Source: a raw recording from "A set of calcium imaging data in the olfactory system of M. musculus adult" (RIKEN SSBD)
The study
In vivo two-photon GCaMP imaging of sensory neurons, their axon terminals in olfactory bulb glomeruli, and mitral/tufted cells in adult mice, comparing activity during nasal airflow and during odors at several dilutions.

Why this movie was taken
It is one recording of a series. It shows the olfactory bulb of a living, tracheotomized mouse; GCaMP3 is in mitral/tufted cells (dendrites in glomeruli, inferred). The odor is nonanone, 1:100 (inferred from the file name), with artificial sniffing, one cycle per 0.6 s (inferred). Stimulus times are not recorded; odor onset near 55 s is inferred from signal timing in sampled trials of the series, and the end is unknown. Both panels show the same 509 x 509 µm field. Left: fluorescence in gray. Right: dF/F against the mean of 48-53 s; black no change, red +30%, yellow +80%, white +150% or more, blue -25%, cyan -50%. 88 frames, 0.429 s apart, cover 39.9 to 77.3 s of an 81 s recording. Frames are 3-frame running means, with no motion or bleaching correction. Single sniffs are not resolved; fast flicker or banding may be aliasing.

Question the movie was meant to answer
Does fluorescence change around the inferred odor time, and if so where, when and in which direction?

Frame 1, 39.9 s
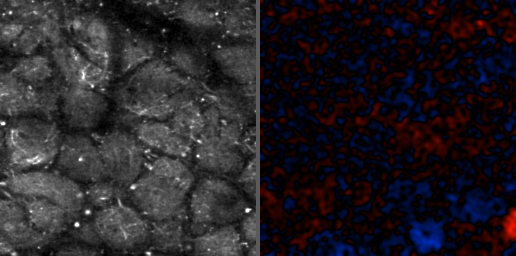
The glomerular layer of the olfactory bulb is at rest before odor, with ongoing activity that differs between glomeruli. Its rounded neuropil compartments, many roughly 100 µm across, are glomeruli; the dark seams between them probably hold unlabelled juxtaglomerular cells, and the broad dark band is probably a blood vessel. The bright strands inside several compartments fit mitral/tufted dendrites carrying GCaMP3.

From other work, each glomerulus collects axons from sensory neurons expressing one odorant receptor. Their glutamate excites mitral/tufted dendrites, while local interneurons inhibit both the axon terminals and the dendrites. Calcium entering the dendrites brightens GCaMP3, so nonanone should raise signal where its receptors converge, and inhibition could lower it elsewhere. Artificial sniffing drives air through the nose, and because sensory neurons can also respond to airflow pressure, the baseline need not be silent.

Most of the field now lies close to the later reference, with fine-grained noise. One glomerulus-sized patch near the lower border sits modestly below that reference, and another at the adjacent side edge sits above it. Such compartment-sized differences suggest slow spontaneous or airflow-linked fluctuations in individual glomeruli, although slight tissue movement could contribute, particularly at the edge.

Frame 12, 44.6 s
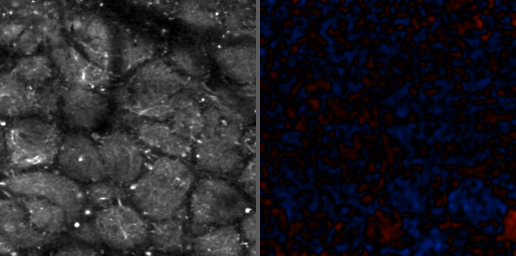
The bulb is still in its pre-odor state, and individual glomeruli keep fluctuating independently, with no shared response. The glomerulus near the lower side edge dips as a whole compartment around 42.9 s, nearly recovers by 43.8 s, then dips weakly again. The neighbour crossed by bright, branching dendrites rises modestly by 42.5 s and then partly subsides, while the low patch beside it recovers by 42.0 s and dips weakly again by 44.6 s.

These changes fill glomerular outlines and differ in sign between neighbours, so they favour shared changes in dendritic calcium within each glomerulus over tissue drift. Mitral/tufted dendrites there probably share fluctuating sensory input, including airflow-driven input, balanced by local inhibition. Some swings take about a second, so "slow" in my earlier note was too general, though aliased sniff-locked activity could mimic them.

The patch at the side edge instead drains steadily, from about +20% at 40.3 s to about +9% now. The field shifts by only about 0.2 µm meanwhile, so edge movement is an unlikely cause. A second recording of this field shows the same decay, so this glomerulus is probably relaxing from a state tied to the start of each trial, such as airflow onset, rather than fluctuating by chance. Any odor response must exceed this local baseline variability.

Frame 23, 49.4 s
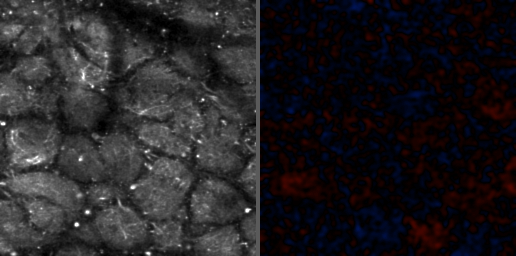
The mitral/tufted network is still in its pre-odor state, with single glomeruli drifting above and below their own baseline and no response spreading across the field. The small glomerulus at the lower border swings most: low at 45.5 s, slightly high at 46.8 s, low again at 48.5 s and high now. Its neighbour with the branching dendrites goes the other way at several of these moments, losing its earlier rise and dipping around 46.3-46.8 s. Lateral inhibition through interneurons could produce such opposition, but independent input or sniff-locked activity aliased with different phases would look similar.

The glomerulus near the lower side edge moves from low to weakly high by 48.5 s, and an elongated glomerulus on the opposite side is modestly raised now. The side-edge patch has lost the rest of its elevation, completing its slow decay. These modest, reversible swings fit fluctuating airflow-driven or spontaneous input, and they set the background an odor response must exceed.

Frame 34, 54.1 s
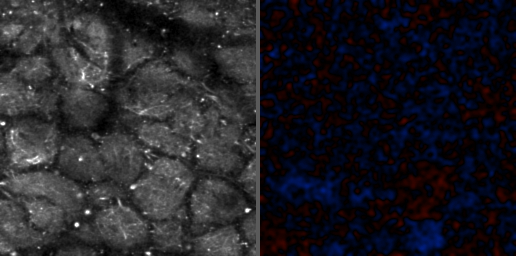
The mitral/tufted network still shows local, glomerulus-by-glomerulus fluctuation and no recognisable odor response just before the inferred onset. Dendritic calcium probably falls across the whole glomerulus near the lower side edge: it is weakly high at 51.1 s, below reference by 51.9 s, lowest around 52.4 s and largely recovered now. The small lower-border glomerulus falls at the same time but stays low, while the large glomerulus between them has just risen modestly. The elongated glomerulus drops by 50.2 s, returns toward reference, then dips again from 53.2 s.

The small glomerulus and its neighbour with branching dendrites were both raised at 51.1 s, which weakens my earlier suggestion of lateral inhibition between them; shifting airflow-driven or spontaneous input could pair and unpair glomeruli this way, as could aliasing. A faint low bias also appears elsewhere after 53 s, but it is too weak and patchy to call suppression.

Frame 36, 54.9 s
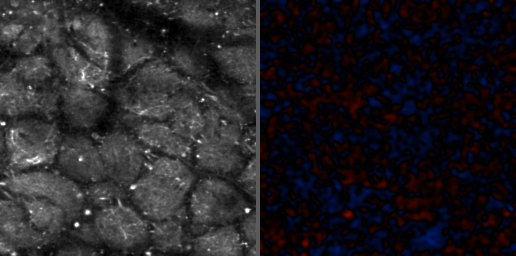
The mitral/tufted network is still near rest at the edge of the inferred onset, and no nonanone response can be recognised yet. The main change is a relaxation of earlier local swings. The elongated glomerulus stays low through 54.5 s, then recovers about half of its dip by 54.9 s. The small lower-border glomerulus remains below reference but less deeply, and the large glomerulus beside it loses a little of its small rise. Dendritic calcium is probably settling as spontaneous or airflow-driven input fluctuates, with no sign of a common drive.

Around the dim, round glomerulus below the dendrite-rich one, a weak rise appears at 54.5 s and persists patchily. It is no larger than the pre-odor swings and does not fill a clear outline, so it cannot be called odor-evoked. A sharp increase at a bright punctum near the lower border could reflect slight tissue movement and is not good evidence of glomerular activation.

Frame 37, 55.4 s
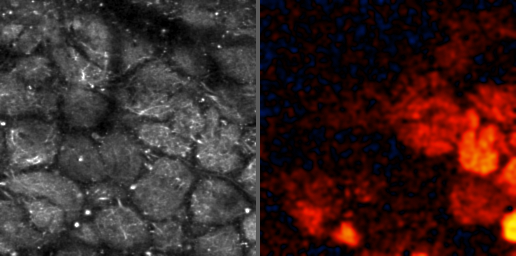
A subset of glomeruli now switches on almost together, the first change well beyond the pre-odor swings and probably the start of the nonanone response. Calcium rises most in a glomerulus cut off by the lower side edge, to roughly +80%, then in the lobed glomerulus further up that side, its edge neighbour and a small compartment near the opposite lower border. The group of glomeruli beside the lobed one and several others rise more modestly.

The mitral/tufted dendrites brighten in place within glomerular outlines, which argues against tissue movement. Sensory axons carrying nonanone-sensitive receptors are probably releasing glutamate there, with graded strength reflecting receptor affinity and local inhibition. The large central-lower glomerulus, the dim pair beside it and the dendrite-rich glomeruli stay near reference, so the drive is selective; no clear suppression appears. Because frames are running means, this first step may be sharper and larger than it looks.

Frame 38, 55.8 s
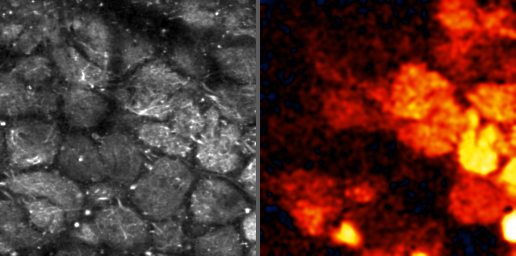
The nonanone response is recruiting more glomeruli, so excitation of the mitral/tufted network is spreading. The glomerulus cut off by the lower side edge reaches the +150% display limit. The lobed one doubles to about +85%, but a single abrupt step averaged over three frames would climb in the same way, so its own drive need not still be growing. Recruitment is clearer elsewhere: the large strand-filled glomerulus beside it, weak a frame ago, now rises throughout its outline to about +45%. A cluster beyond the dark vessel, in the upper corner, was near reference and now joins in. These later units probably receive weaker or slower sensory drive, perhaps strengthened by another sniff; the running mean stretches the ramp but should not by itself create such differences in order.

The glomerulus just below the lobed one climbs from about +18% to +30%, a smaller response than its neighbour's but with a similar early onset. The dim round glomerulus now responds modestly as a whole, up to about +20%. The dim pair and large central-lower glomerulus stay near reference: the spread remains selective, without clear suppression.

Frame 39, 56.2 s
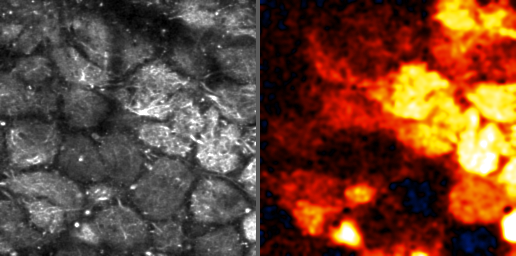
The nonanone response is still growing in the later-recruited glomeruli, and a weak fall in calcium now accompanies it at the lower border. The large strand-filled glomerulus and the group beside it climb from about +45% to +70-90%, as does the cluster beyond the vessel. Further sniffs may be adding glutamate release from sensory axons faster than dendritic calcium is cleared there, although GCaMP3 kinetics and frame averaging also slow the apparent climb. The lobed glomerulus and the small compartment near the opposite lower border approach the +150% display limit, but they get there in three nearly equal steps, which is how averaging would render one abrupt rise. Early responders thus probably switch on within one frame, while their neighbours take longer. The dendrite-rich glomerulus also begins to rise along its edge.

The glomerulus just below the lobed one strengthens throughout, to about +50%. Meanwhile a glomerulus at the lower border near the strong responders slips to about -3%, and the core of the large central-lower one dips slightly. Lateral inhibition through interneurons could cause this, but the dips are hardly larger than pre-odor swings. The dim pair remains near reference, so excitation is still selective.

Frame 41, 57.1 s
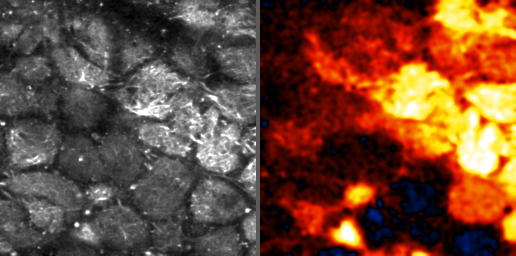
The nonanone response crests and then splits into sustained, rising and already falling glomeruli, so the network is no longer simply building excitation. The lobed glomerulus stays near the display limit. The large strand-filled one, the edge neighbour and the cluster beyond the vessel peak at 56.7 s, at roughly +115%, +125% and +100%, and have begun to slip by 57.1 s. The dendrite-rich glomerulus, near reference at response onset, strengthens along its outline, probably through slower sensory drive, and the small dendrite-bearing glomerulus beside the elongated one climbs to nearly +80%.

Dendritic calcium meanwhile falls in several early or modest responders. The elongated glomerulus fades from 56.7 s, as does the brighter one below it, though less completely; the dim round glomerulus holds until 56.7 s, then loses about half of its rise. The glomerulus cut off by the lower side edge drops from the display limit to about +90%. Inhibition from interneurons or weakening sensory input could end these responses early, but aliased sniffs could mimic such quick falls.

The large central-lower glomerulus stays marginally low in its core, and part of a lower-border neighbour joins it. Odor-evoked suppression is possible, but these dips remain within pre-odor swings.

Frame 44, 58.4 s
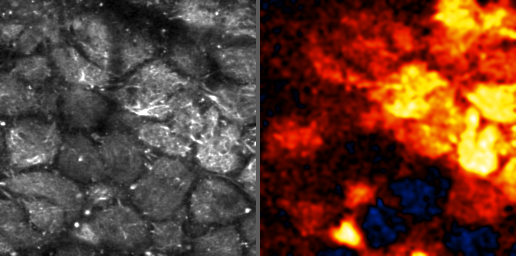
Excitation in the mitral/tufted network has passed its peak in the strongest responders, while suppression is becoming clearer in their neighbours. Dendritic calcium falls fastest in the glomerulus cut off by the lower side edge, from about +90% to +14% by 58.0 s and near reference by 58.4 s. The one just below the lobed glomerulus fades more gradually, to roughly +20%, and the small dendrite-bearing one loses about 40% of its rise. The lobed glomerulus, its edge neighbour and the large strand-filled one fall from their peaks but remain strongly active, so decay is glomerulus-specific. Receptor adaptation and presynaptic inhibition of sensory terminals could both contribute.

A strand-filled glomerulus near the opposite side edge instead rises to a little over +20%, which argues against simple bleaching or odor withdrawal everywhere.

The large central-lower glomerulus and two lower-border glomeruli now sit 3-4% below reference across most of their outlines. In one lower-border unit this already exceeds its own pre-odor range, which strengthens the case for odor-evoked suppression. Lateral inhibition could cause it, but so could reduced airflow-driven input: when glutamate onto these dendrites was imaged directly, suppressed calcium nearly always came with reduced glutamate (PMC8059884).

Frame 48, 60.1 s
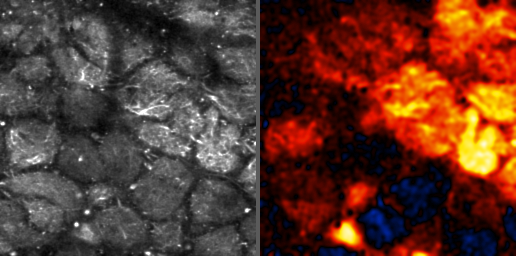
The nonanone response is now settling into slow, uneven decay, while suppressed glomeruli stay suppressed. Dendritic calcium falls fastest in the glomerulus just below the lobed one, which drops from about +20% to +7% by 59.2 s and then holds there. The lobed glomerulus touching it stays strongly active, as does the small compartment near the opposite lower border. The large strand-filled glomerulus and the cluster beyond the vessel fade gradually, and the strand-filled one near the opposite side edge holds its modest rise. Such different time courses in adjacent units suggest that sensory drive adapts, or inhibition acts, glomerulus by glomerulus.

The early responder cut off by the lower side edge now dips below reference, so excitation may be giving way to inhibition there, although pre-odor swings were similar. The large central-lower glomerulus stays low and a lower-border neighbour deepens slightly, which outlasts the earlier one-second swings and supports suppression by lateral inhibition or reduced input.

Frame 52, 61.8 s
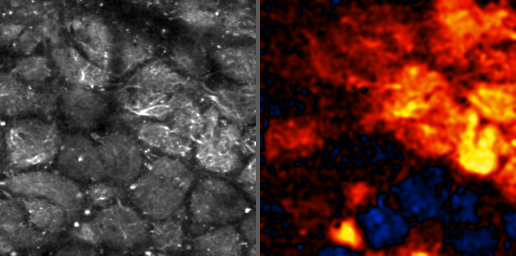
Inhibition or lost sensory drive is now gaining ground while the surviving nonanone response keeps decaying slowly. The glomerulus just below the lobed one crosses from faintly positive at 60.5 s to partly below reference by 61.4 s, and much of its inner half stays low through 61.8 s. An initially excited unit may thus be following the early responder at the side edge into undershoot. Interneurons recruited by the still-active lobed glomerulus could cause this, as could adapted sensory neurons driving less glutamate release than they did at baseline. A pre-odor-type fluctuation is not yet excluded.

The large central-lower glomerulus deepens to about -5% and fills its outline by 61.8 s, while its lower-border neighbour reaches about -8%. Both now lie beyond the range in which they swung before odor, so fluctuation alone no longer explains them. Meanwhile the lobed glomerulus, the large strand-filled one, the group beside it and the cluster beyond the vessel all lose calcium gradually, roughly 10-20% of their remaining rise. Dips confined to particular glomeruli argue against uniform bleaching, though bleaching could add to the slow decline.

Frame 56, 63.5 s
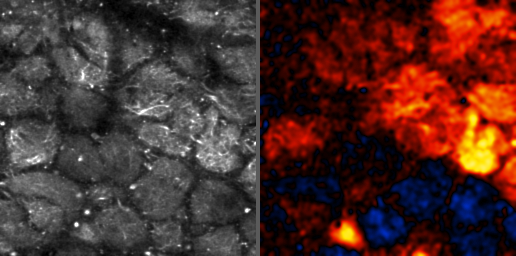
Undershoot is extending through one glomerulus that nonanone first excited. The one just below the lobed glomerulus, low only over its inner half at 61.8 s, falls until nearly its whole outline lies about 5% below reference by 63.5 s. The dip persists, but it is no deeper than this unit's own pre-odor dips, so a fluctuation riding on a decaying response is still possible. The elongated glomerulus, another early responder, slips only 1-2% below reference around 63.1-63.5 s, well within its pre-odor range. The small dendrite-bearing glomerulus beside it loses most of its remaining rise.

Adapted sensory neurons driving less glutamate release, or inhibition from the neighbouring lobed glomerulus, could each lower the first unit, and the movie cannot separate them. In other mice, glomeruli habituated to a prolonged odor still responded normally when their sensory axons were stimulated directly, which places much of such adaptation in the nose rather than at the terminals (PMC4585128).

Meanwhile the large strand-filled glomerulus, the group beside it and the cluster beyond the vessel keep losing dendritic calcium gradually, while the lobed one barely declines. The large central-lower glomerulus and its lower-border neighbour hold their suppression without clearly deepening.

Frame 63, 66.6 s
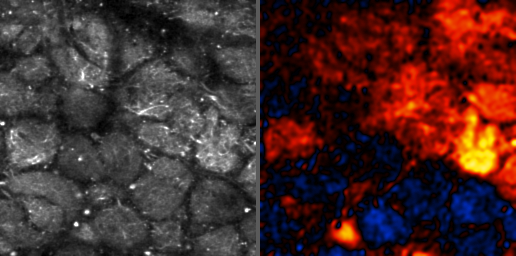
The nonanone response keeps waning glomerulus by glomerulus, with no synchronous drop that would mark odor withdrawal. The lobed glomerulus's edge neighbour holds until about 64.8 s, then falls toward +40%. The large strand-filled glomerulus, the group beside it and the cluster beyond the vessel fade more steadily. The lobed one declines only slightly, while the strand-filled one near the opposite side edge keeps its modest rise. Sensory adaptation or presynaptic inhibition probably differs between these inputs; residual odor could also prolong the strongest response.

The glomerulus just below the lobed one stays low throughout and reaches about -8%, now beyond its pre-odor dips. In a second recording of this field, however, it stays near or slightly above reference at this stage, so undershoot during the response is not a fixed feature of its odor response. The lower-border glomerulus deepens to about -10%, and the large central-lower one holds near -5%, so suppression persists in both. The elongated glomerulus stays close to reference, with only a weak dip by 66.6 s. Weak, patchy lows now appear in the dim pair and elsewhere, where bleaching could contribute.

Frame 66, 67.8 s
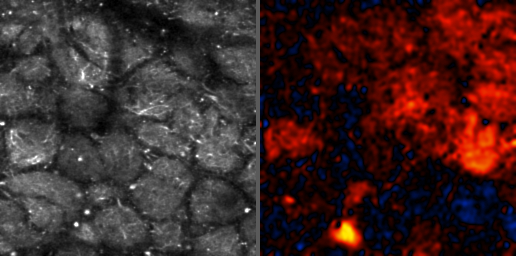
Nonanone drive is probably ending now, because excitation and suppression both collapse toward baseline within about a second. The lobed glomerulus, which had held near +70% at 66.6 s, begins falling by 67.0 s and drops to about +47% at 67.4 s and +36% by 67.8 s. Its edge neighbour, the large strand-filled glomerulus and the cluster beyond the vessel largely hold until 67.4 s, then drop together by more than a third. This is the near-synchronous fall that was missing before.

At the same time, both suppressed lower-border glomeruli lose most of their dips, and the large central-lower one moves toward reference while the inner member of the dim pair rises slightly above it. The unit just below the lobed glomerulus recovers only partly. Bleaching cannot raise these low glomeruli, so a change in sensory drive, with interneuron inhibition easing as a result, fits better. Odor withdrawal remains an inference.

The small compartment near the lower border instead gains calcium, perhaps through released inhibition or persistent input, while the strand-filled glomerulus near the opposite side edge nearly keeps its modest rise.

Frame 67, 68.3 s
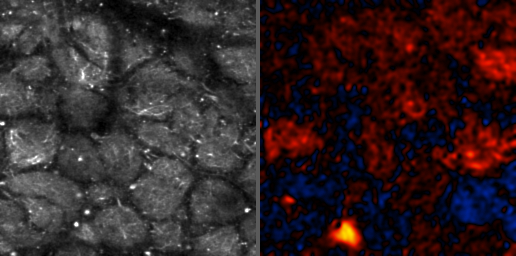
Excitation keeps collapsing across most glomeruli, fitting the end of nonanone drive, but undershoot deepens in some units, so the network does not simply return to rest. The lobed glomerulus falls from about +36% to +15%, most sharply in its upper lobes. The large strand-filled glomerulus loses most of its rise, and part of the group beside it crosses slightly below reference. Above the lobed one, a glomerulus at the side edge keeps about +20% and even gains slightly, so the shared collapse does not reach it.

The unit just below the lobed glomerulus deepens across its outline, and the elongated one dips again, while the large central-lower glomerulus turns weakly positive. The inner member of the dim pair, silent until the collapse, climbs to about +8%, which looks like an off-response. Adapted sensory neurons or lingering inhibition could produce the lows, with bleaching adding a small bias; release from inhibition could produce the rise.

The small lower-border compartment stays above +70% at its centre, suggesting that its drive outlasts or differs from the shared odor input. The strand-filled glomerulus at the opposite side edge instead slips to about +13%, so it is partly following the collapse.

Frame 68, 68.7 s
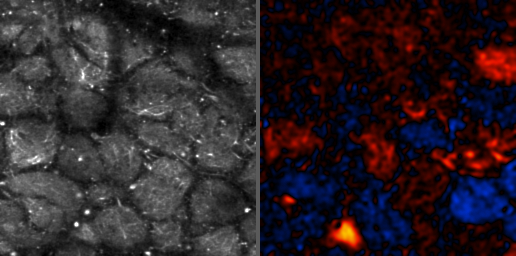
The mitral/tufted network is moving from odor excitation into a mixed off-state, with several former responders falling below rest and one previously quiet unit rising. Calcium in the lobed glomerulus drops further, leaving its upper part near reference and a rise of about +30% along scattered strands and spots. These may be dendrites clearing calcium more slowly, though slight tissue movement could sharpen such edges. In the group beside it, one glomerulus falls below reference across nearly its whole outline, and the unit below the lobed one deepens to about -10%. The lower-border glomerulus crossed by branching dendrites, which had briefly recovered, is low again. This spreading undershoot fits reduced drive from adapted sensory neurons or lingering interneuron inhibition.

The inner member of the dim pair instead rises throughout its outline to about +12%. It varied by less than 2% before odor and hardly responded during it, so this is more than a baseline swing and probably a rebound as inhibition lifts, or sensory drive specific to odor offset. The large central-lower glomerulus is faintly positive, at the limit of its pre-odor range. The side-edge glomerulus above the lobed one still edges upward, while the small lower-border compartment begins to fade but remains strongly raised, so activity in both outlasts the shared collapse.

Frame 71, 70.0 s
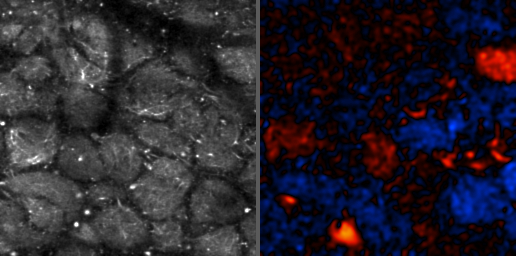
Undershoot is now spreading through the former responders as the mitral/tufted network settles into its off-state. The upper lobed glomerulus slips below reference by 69.1 s, and the large strand-filled one and the cluster beyond the vessel follow by about 69.6 s. In the group beside them, the low area widens into neighbouring neuropil. Such a broad fall fits adapted sensory terminals releasing less glutamate, or lingering interneuron inhibition, with bleaching adding a small bias.

Not every unit follows: the side-edge glomerulus above the lobed one holds its rise and even firms slightly, so it may receive renewed or separate sensory drive. The small lower-border compartment begins to fade, while the unit below the lobed one stays low but stops deepening.

The thin strands stay raised almost unchanged while the surrounding neuropil falls, and a sharp low spot persists nearby, so slow calcium clearance in dendrites, suggested earlier, now looks less likely than slight tissue displacement.

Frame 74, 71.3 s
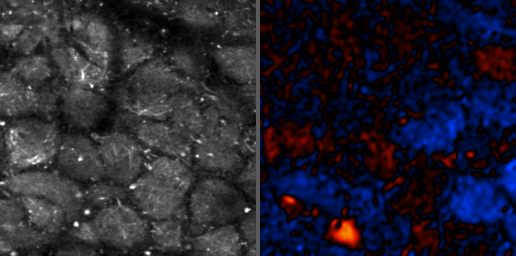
The mitral/tufted network is settling deeper into its off-state, as the last large glomerulus to resist the collapse now loses its drive. Calcium in the side-edge glomerulus above the lobed one falls smoothly and as a whole, from about +23% to +7%, so its late firming was brief. Sensory input that outlasted its neighbours', or a fluctuation of airflow-driven input, could explain this delay.

Below it, undershoot fills more of the lobed glomerulus and adjoining neuropil, while the low unit in the group beside it and the one beneath the lobed glomerulus stay 10-13% low. This persistence still fits reduced sensory drive or lingering inhibition; quiet neuropil is only about 2% low, so bleaching can explain little of it.

The raised strands mostly fade over the same second, so my preference for displacement over slow dendritic clearance was too strong: the field does not move back sideways meanwhile, although a small shift in depth could look similar. The small lower-border compartment stays strongly raised rather than continuing to fade, and the inner dim glomerulus loses about a third of its off-rise.

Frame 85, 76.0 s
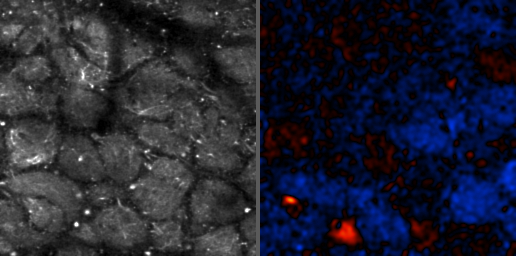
The mitral/tufted network now carries little odor excitation, and individual glomeruli again drift up and down much as they did before odor, around a lowered level in several former responders. The small lower-border glomerulus rises as a whole by 72.1 s and is still weakly raised at 76.0 s. It stayed mildly positive during the odor response, and it was the most variable unit beforehand, so this is probably fluctuating input rather than release from suppression. Its branching-dendrite neighbour eases to about -2% near 74 s and then sinks to about -9%. The large central-lower glomerulus loses its faint rise after 73.4 s.

The undershoot below the lobed glomerulus eases by 73.8 s and then deepens again, so fluctuating input is probably superimposed on adapted sensory drive or lingering inhibition. In the group beside the large strand-filled one, the low hardly changes, at about -11%, so the state there is steadier. The side-edge glomerulus regains some rise by 73.8 s before fading. The small lower-border compartment falls to about half of its 71.3 s level by 75.2 s and then gains slightly, remaining clearly raised. The weak lows spreading elsewhere could include bleaching.

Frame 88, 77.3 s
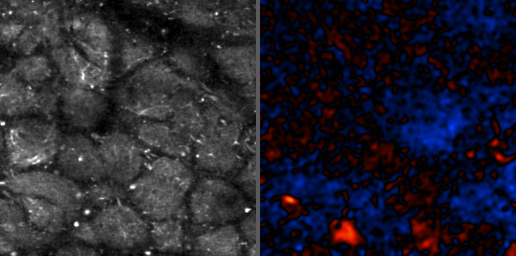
The mitral/tufted network is still recovering unevenly from nonanone, with undershoot easing in some glomeruli while it persists in others. The unit below the lobed glomerulus loses part of its dip steadily from 76.4 s, as do its neighbour at the side edge and the lower-border glomerulus with branching dendrites, fitting recovery of sensory release or waning inhibition, though earlier easing there reversed. Beside the large strand-filled glomerulus, the low instead persists at about -12%.

The large central-lower glomerulus, suppressed during the response, becomes weakly positive across much of its outline by 77.3 s. This could be rebound, but pre-odor swings were as large. The small lower-border glomerulus rises again as well, in keeping with its variable input. The small compartment stays clearly raised and gains slightly, to about +35%, so it probably has separate drive or a shifted baseline.

Thin curved strands near the side edge brighten without their surrounding neuropil, making slight tissue displacement likelier than glomerular activation. Overall, odor excitation has largely gone, but the network has not fully regained its reference state.

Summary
Sensory axons excite mitral/tufted dendrites within glomeruli, while local interneurons restrain both; dendritic GCaMP3 reports the resulting calcium. From 39.9 to about 55 s, single glomeruli fluctuated independently, probably from airflow-driven or spontaneous input, while one at the side edge relaxed from a raised state. At 55.4 s a subset switched on nearly together, as abruptly as the frame averaging can show, and slower glomeruli joined a frame or two later, with most peaks by 56.7 s. From about 57 s, time courses diverged: the glomerulus cut off by the lower side edge faded within two seconds, the lobed one decayed from about +140% to +75% but stayed strong until 66-67 s, and the strand-filled one near the opposite edge rose late. The large central-lower glomerulus and two lower-border units, including the one crossed by branching dendrites, fell 4-10% below reference. Between 67.0 and 68.7 s most excitation collapsed, probably as nonanone ended. Several former responders then undershot rest by roughly 5-20%, while the inner member of the dim pair rose only after the collapse. At 77.3 s recovery was incomplete.

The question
Yes: fluorescence changes around the inferred odor time. The rise first appears at 55.4 s (only small, local swings up to 54.9 s), is strongest in the lobed glomerulus, its neighbours, the cluster beyond the vessel and a small lower-border compartment, and largely ends at 67.0-68.7 s. Decreases are weaker and more local: during the response in the central-lower and two lower-border glomeruli, where by 61.8 s they exceed each unit's pre-odor range, and afterward in former responders. Bleaching is a minor contributor, because quiet neuropil falls only about 2-3%, and the field drifts sideways by less than 1 µm. A second recording of the same field repeats the onset, the collapse, the suppression of the branching-dendrite unit and the later undershoots. The movie answers where, when and in which direction clearly for increases and fairly well for decreases. Attribution to nonanone is only partial, because stimulus times and an odorless control are missing.

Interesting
1. Undershoot after excitation. After the collapse, a glomerulus in the group beside the strand-filled one and the unit just below the lobed one settled near -10%, and a side-edge neighbour lower still; the second recording shows the same. The unit below the lobed one also dipped before the collapse, but not in the second recording, so only the later undershoot looks robust. Adapted sensory neurons or lingering inhibition could explain it; in other mice such habituation was mainly peripheral (PMC4585128). Imaging sensory terminals and mitral/tufted dendrites together, with and without GABA-B blockade, would test it.

2. Activity outlasting the collapse. The small lower-border compartment stayed above +70% at 68.3 s and near +35% at 77.3 s, again in both recordings. It could have persistent input, recurrent excitation or a shifted baseline. The persistence is clear, its meaning uncertain. Longer recordings would help.

3. Suppression near strong excitation, and a rise at its end. Quiet glomeruli fell while others were excited and moved toward reference at 67.4-67.8 s, though the branching-dendrite one sank again within a second. The inner dim glomerulus climbed to about +12% at 68.7-69.5 s, far outside its pre-odor range, and rose more weakly in the second recording. Lateral inhibition and rebound, or reduced and then renewed sensory drive, could cause these changes; glutamate imaging elsewhere favours lost excitatory input for most mitral/tufted suppression (PMC8059884). I am fairly confident of the pattern, less so of the mechanism. Varying airflow and odor dilution, or silencing interneurons, would separate them.

